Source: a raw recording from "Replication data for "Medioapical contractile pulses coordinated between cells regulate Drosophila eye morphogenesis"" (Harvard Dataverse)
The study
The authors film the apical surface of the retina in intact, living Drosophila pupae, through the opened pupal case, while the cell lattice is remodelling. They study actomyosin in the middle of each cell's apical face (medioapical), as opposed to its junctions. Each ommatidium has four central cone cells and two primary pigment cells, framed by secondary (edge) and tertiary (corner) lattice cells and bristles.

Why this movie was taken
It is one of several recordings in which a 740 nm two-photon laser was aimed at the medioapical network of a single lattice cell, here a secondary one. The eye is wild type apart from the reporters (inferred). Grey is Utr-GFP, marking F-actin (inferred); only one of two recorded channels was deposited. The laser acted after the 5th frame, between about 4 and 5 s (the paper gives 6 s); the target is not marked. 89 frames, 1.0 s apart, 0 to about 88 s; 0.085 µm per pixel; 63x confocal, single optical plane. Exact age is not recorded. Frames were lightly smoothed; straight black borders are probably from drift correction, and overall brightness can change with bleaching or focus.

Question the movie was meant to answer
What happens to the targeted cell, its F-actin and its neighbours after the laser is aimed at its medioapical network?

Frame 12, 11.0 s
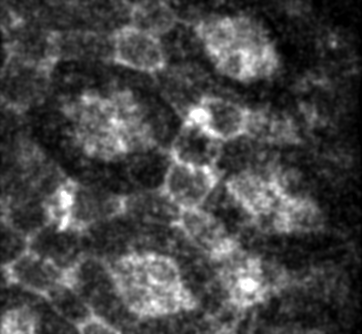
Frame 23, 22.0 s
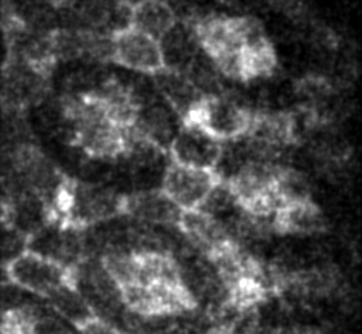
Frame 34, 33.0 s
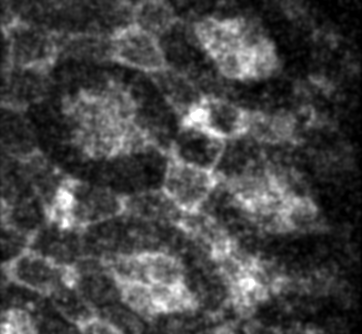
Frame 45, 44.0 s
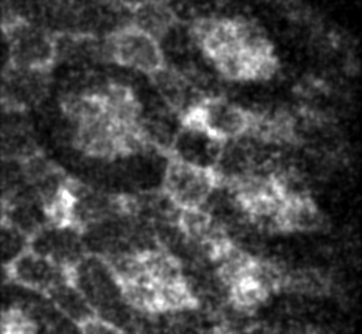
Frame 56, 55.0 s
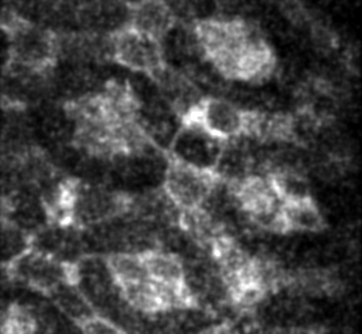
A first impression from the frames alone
Apical widening outlasts the loss of medial F-actin by almost a minute. Seen: medial F-actin drops at the cut and reaches pigment-cell level by about 30 s. The apex then goes on widening slowly, from about 15% at 33 s to about a third by 66-84 s, with no fast recoil and an unbroken junctional belt. Inference: removing the meshwork does not simply release stored elastic tension. The belt and surroundings may creep viscously, the belt may remodel because it has lost its medial partner, or neighbours may pull actively. In a simple spring-and-drag picture, most widening should come early and then level off. Growth that is nearly steady for a minute suggests a change in rest length or a sustained external pull. Slow focus drift could contribute late.

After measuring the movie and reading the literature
Cut cell keeps widening after actin loss
After a laser removes most of the visible actin mesh across the top of one fly-eye lattice cell, its top surface keeps widening for about another 50 seconds, as do three of the other five filmed targets (the remaining two could not be measured), while three uncut cells in the main movie do not widen; the cause is untested.

The decisive controls are missing: no sham irradiation, no Rok inhibition, no cut neighbours. What follows is a measured lag with an inferred cause.

When the medial F-actin of a lattice cell is cut, most of its signal goes within half a minute, but its apex needs more than a minute to widen. In the main movie the outline grows from 10.98 um2 to 1.14-fold at 32 s and 1.34-fold at 80 s; by 30 s medial signal has made 82% of its drop and the area at most 37% of its gain. None of three uncut lattice cells had widened by 80 s. The result does not depend on frame averaging or tracker settings (1.34-1.35 at 80 s) nor on the interior going dark, and it persists in the differently focused frames 86-89. In the sister movies 3 of 5 targets could be measured and all three also went on widening; none of 36 random untargeted positions exceeded its target at 82 s, although one did at 30 s. That makes 4 of 4 measurable targets, in 6 movies.

Growth is not strictly steady: 0.67, 0.21, then 0.44%/s. The inference that it argues against release of stored tension is only partly supported. The record cannot separate a line from an exponential, nor resolve a sub-second recoil. One secondary sister clearly levels off with a time constant of about 37 s, and one tertiary does so to 84 s at about 18 s; the other tertiary is undecided. Slow viscous or viscoelastic spreading, one of the first reader's own options, is the simplest account; amnioserosa cells are described that way. Against it, the main curve re-accelerates, and one sister fit over 175 s prefers a line with a jump, though on a drifting outline.

One local feature, in one cell, is that widths mostly saturate by about 50 s while the lower border moves on and supplies about three-quarters of the later gain. The cell behind it appears to shrink by a quarter by two methods, but its borders are blurred and plane-sensitive, and its total medial signal does not rise. Active pull is possible, not shown. Bleaching of the probe may exaggerate the first drop, although the dark area spreads gradually.

Medial cuts in Xenopus also open the apex by 18 s. New here is the minute-scale lag in fly lattice cells; the source paper, unread, may already contain it. I rate this a new case of a known kind.

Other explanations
1. Active contraction of the neighbour drives the late phase (about 20%). For: three-quarters of the gain after 46 s is on that side; its area falls by two methods. Against: no gain in total medial signal; late borders fuzzy and plane-sensitive (0.76 to 0.51 at frame 86); n = 1; a passively compressed neighbour looks the same.
2. Slow loss of residual medial network (18% after 30 s) as sole driver (about 10%). For: the tail is real. Against: 63% of widening for 18% of loss; in Eye_3_3 medial signal is near its minimum by 16-20 s while area goes from 1.6 to 2.2 by 60 s.
3. Bleaching of Utr-GFP exaggerates the immediate drop, so the true network is lost later and the lag is shorter (not separable here; about 10% as main account of the lag). For: only one F-actin probe was measured. Against: the dark area spreads from a small spot over tens of seconds in main, Eye_2_2 and Eye_3_2, not as an instant uniform dimming.
4. Junctional belt remodelling or rest-length change: untested. Belt signal falls 177 to 153, but uncut cells also fade 1-9%.
5. Wounding or swelling by the laser: not excluded without sham; belt looks unbroken.
6. Focus drift or segmentation bias (under 5%): 0 of 3 uncut cells widened; settings and dimming tests null.
7. Ordinary relaxation phase of pulsing: low; 4 of 4 measurable targets widened, 0 of 36 null positions exceeded the target at 82 s.

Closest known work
Nearest: PMC6424563 (passages read), Xenopus epithelium, laser cuts of medial-apical F-actin; control cells opened 3.0 um perpendicular to the cut after 18 s. Same: cutting the medial network expands the apex. Differs: Xenopus, line cut, 18 s readout. Left as new: the lag between loss of medial signal and area over 80 s, in fly lattice cells, in 4 measurable targets; the passages read do not show that comparison.
PMC4656187 (passages read): amnioserosa cells as a contractile viscoelastic fluid, with low elastic strain; natural pulses, no cuts of its own in the passages read.
PMC3997421 (passages read): amnioserosa cuts across 3-4 cells, relaxation constants from recoil; not single-cell medial cuts.
Source PMC10737437: not opened.

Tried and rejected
Fixed-threshold dark areas leak in both tertiary movies; not used there. Ridge tracking fails in Eye_3_2. Late outlines in Eye_3_3 and Eye_2_3 drift to outer structures, so 100-175 s areas are not relied on. Watershed leaves out part of the target before the cut, so its 1.92-fold total is rejected and only its 8-80 s change is used. Linear against exponential fitting is inconclusive in the main movie. Negative correlations with uncut cells (-0.70 to -0.86) are shared slow trends, not evidence of coupling. One guessed preprint id failed.

